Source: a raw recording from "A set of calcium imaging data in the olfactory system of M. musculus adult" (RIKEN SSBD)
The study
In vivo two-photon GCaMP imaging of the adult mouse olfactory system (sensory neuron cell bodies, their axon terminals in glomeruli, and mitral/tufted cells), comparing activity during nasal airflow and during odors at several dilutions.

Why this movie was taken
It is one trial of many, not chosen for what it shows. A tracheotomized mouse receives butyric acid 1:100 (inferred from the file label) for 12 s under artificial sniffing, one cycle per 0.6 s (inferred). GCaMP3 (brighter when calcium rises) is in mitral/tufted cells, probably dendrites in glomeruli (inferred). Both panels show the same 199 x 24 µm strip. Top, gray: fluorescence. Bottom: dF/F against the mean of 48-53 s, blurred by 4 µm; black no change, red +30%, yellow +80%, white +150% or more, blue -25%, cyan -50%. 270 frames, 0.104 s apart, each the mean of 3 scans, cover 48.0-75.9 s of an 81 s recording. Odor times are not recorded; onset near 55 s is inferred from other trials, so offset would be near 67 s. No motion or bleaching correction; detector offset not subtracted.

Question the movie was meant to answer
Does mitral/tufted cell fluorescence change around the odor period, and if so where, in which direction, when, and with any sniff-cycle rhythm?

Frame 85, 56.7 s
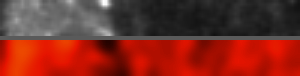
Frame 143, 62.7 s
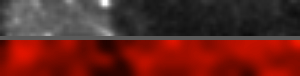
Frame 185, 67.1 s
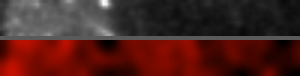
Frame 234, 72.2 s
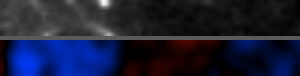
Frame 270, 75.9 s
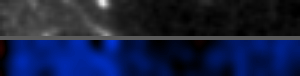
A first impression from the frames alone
The surround stays excited for about a second after the glomerulus has switched to suppression. Seen: at 67.9 s the tufts are below baseline while the whole adjacent dim tissue is still clearly raised. At 68.6 s the opposition is stronger, with tufts deeply below and dim tissue raised along its full length. By 69.5 s most dim tissue is near baseline. The sign changes across a few micrometres, so scattered tuft light cannot cause it. Inference: the dim tissue has its own source, such as dendrites of other glomeruli with slower offset or surrounding neuropil. Its late activity could take part in inhibiting the glomerulus through interglomerular interneurons, though the timing alone does not show cause.

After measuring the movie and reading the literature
Dim tissue outlasts its neighbouring glomerulus after odor ends
When an odor ends, one glomerulus (a smell-processing unit) in the mouse brain drops below its resting signal within about half a second, while the dim tissue beside it stays raised for a further three to five sniffs, about two to three seconds, in four of four recordings of the same spot.

At the end of a 12 s butyric acid pulse the mitral/tufted tuft in this strip falls through its pre-odor level at 67.86 s and reaches its floor with a time constant near 0.3 s. The dim tissue a few micrometres away stays above its highest baseline sniff while the tuft is below its lowest, for 5, 4, 4 and 3 consecutive sniffs in four of four trials. The reader's observation holds; 'about a second' describes the half-decay and is short for the full tail.

The reader's inference needs narrowing. Linear scatter from the tuft is excluded: it predicts the wrong sign in four of four. But when I let the tuft trace pass through a rectifying or quadratic step and slow decay, it produced a positive tail, in some trials as large as observed. Slow, unsuppressed processes of the same cells therefore remain possible for the mean tail. What no tuft-driven model produced is the rhythm: after offset the dim tissue keeps its sniff modulation (2.0-2.5) where the models give at most 0.17 and the tuft shows none above noise. That rhythm has the size it had before odor, so it shows an independent airflow-following source, not an odor-specific one. The lag of 122-128 ms that exists only during odor, and the later onset, also favour a separate source.

Pooled processes of other glomeruli's M/T cells fit best, at about 60%. Their plane is unknown: the odor response follows faint structures, but the tail is nearly even and its fine map repeats poorly. Diffuse M/T signal outside active glomeruli is known under anesthesia and attributed to lateral dendrites (PMC3610170); slow and fast offsets in different glomeruli are known too (PMC8059884). What I did not find in print is the reversal side by side.

A role in inhibition is untested. The tuft is still well below baseline at 75 s in four of four, after the surround has returned or fallen below baseline, so this tissue cannot sustain the suppression.

Limits: one field, one odor, presumably one animal; no stimulus trace, calcium-insensitive channel or no-odor control. Two of four movies shift sideways by about 2.4 pixels, the two stable ones show the same effect, and axial motion is unmeasured. The left edge does not behave as a consistent second surround. Frame averaging, spatial blur and colour scaling cannot make the reversal, which is present in gray cycle means without temporal smoothing. The source paper was not found.

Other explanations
Probabilities are for the main source of the slow tail; 1-5 and the favoured explanation sum to about 100%.
1. Processes of the same glomerulus's cells (such as lateral dendrites) that keep calcium longer and do not show the suppression: about 20%. For: nonlinear glomerulus-driven models reach the mean tail. Against: they give no post-offset rhythm, so a second source is still needed for that.
2. Slow GCaMP3 decay as the main reason: about 8%. The glomerulus falls with tau 0.25-0.37 s with the same sensor, but active suppression speeds that fall, so decay may add to the difference.
3. Motion or blood flow: about 8%. Shared in-plane motion or absorption should modulate the glomerulus too, where no rhythm is detected after offset, and the lag changes with odor. Axial motion is unmeasured and two of four movies shift sideways.
4. Light scattered from this glomerulus, scaled linearly: about 2%; wrong sign in 4 of 4.
5. Detector offset or colour scaling: about 2%. Raw gray differences show it, though the percentages depend on offset.
Within the favoured explanation, out-of-focus light from M/T tissue above or below is as likely as in-plane neuropil; the even profile favours it. Residual odor in the nose may prolong the responses but does not explain the sharp end in this glomerulus.

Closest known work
Nearest: PMC3610170 (passages opened): in M/T GCaMP2 mice under anesthesia, spatially diffuse odor responses outside the active glomerulus, attributed by elimination to M/T lateral dendrites in deeper layers; two-photon images in the glomerular layer showed little diffuse response (space constant 5.7 um). Same: M/T sensor, signal outside the glomerulus. Differs: the passages read do not report opposite sign after offset or a within-sniff lag. Left as new: only that side-by-side reversal and its timing, at one site.
PMC8059884 (passages opened): glutamate onto M/T cells returns fast or slowly after odor, differing by glomerulus; suppressive M/T calcium responses nearly always came with suppressed glutamate, little evidence for lateral inhibition. Same: variable offset speed. Differs: glomeruli compared, not a glomerulus with its surround.
PMC3578271 (passages opened): juxtaglomerular OFF and inhibited cells, inhibited glomerular neuropil. Differs: synthetic dye, other cells; the surround here decays from an ON response.
PMC6367436 (passages opened): lateral inhibition onto M/T cells from few scattered glomeruli, dependent on respiration phase. Bears on the proposed role only.
PMC4219419 (no match); PMC11908152 (only references matched); PMC4633092 (not in the open collection).

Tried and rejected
Linear scatter: rejected, 4 of 4. Linear filters with memory up to 1.6 s and with time constants up to 5 s: predict -2.5 to -0.1, observed +3.3 to +4.6. Rectified and nonlinear filters: NOT rejected for the mean tail, rejected for the rhythm in 4 of 4. Even haze over the whole strip: rejected for the rhythm. Structured in-focus source for the tail: not established. Bright body as a calcium-free control: unusable; partly saturated and falling after offset in files 26 (164 to 143) and 30 (188 to 152). Left-edge columns as a second surround: positive after offset in files 29 and 30, negative in 26 and 27; partly glomerulus after shifts, so against a general claim. Projection and averaging: each frame averages 3 scans and the gray image is lightly smoothed in space; neither can reverse sign over 120 um or for seconds. The 0.6 s boxcar used in checks blurs times by up to 0.3 s; non-overlapping cycle means without it give the same result. The movie is an excerpt (48.0-75.9 of 81 s), so full recovery is not seen.

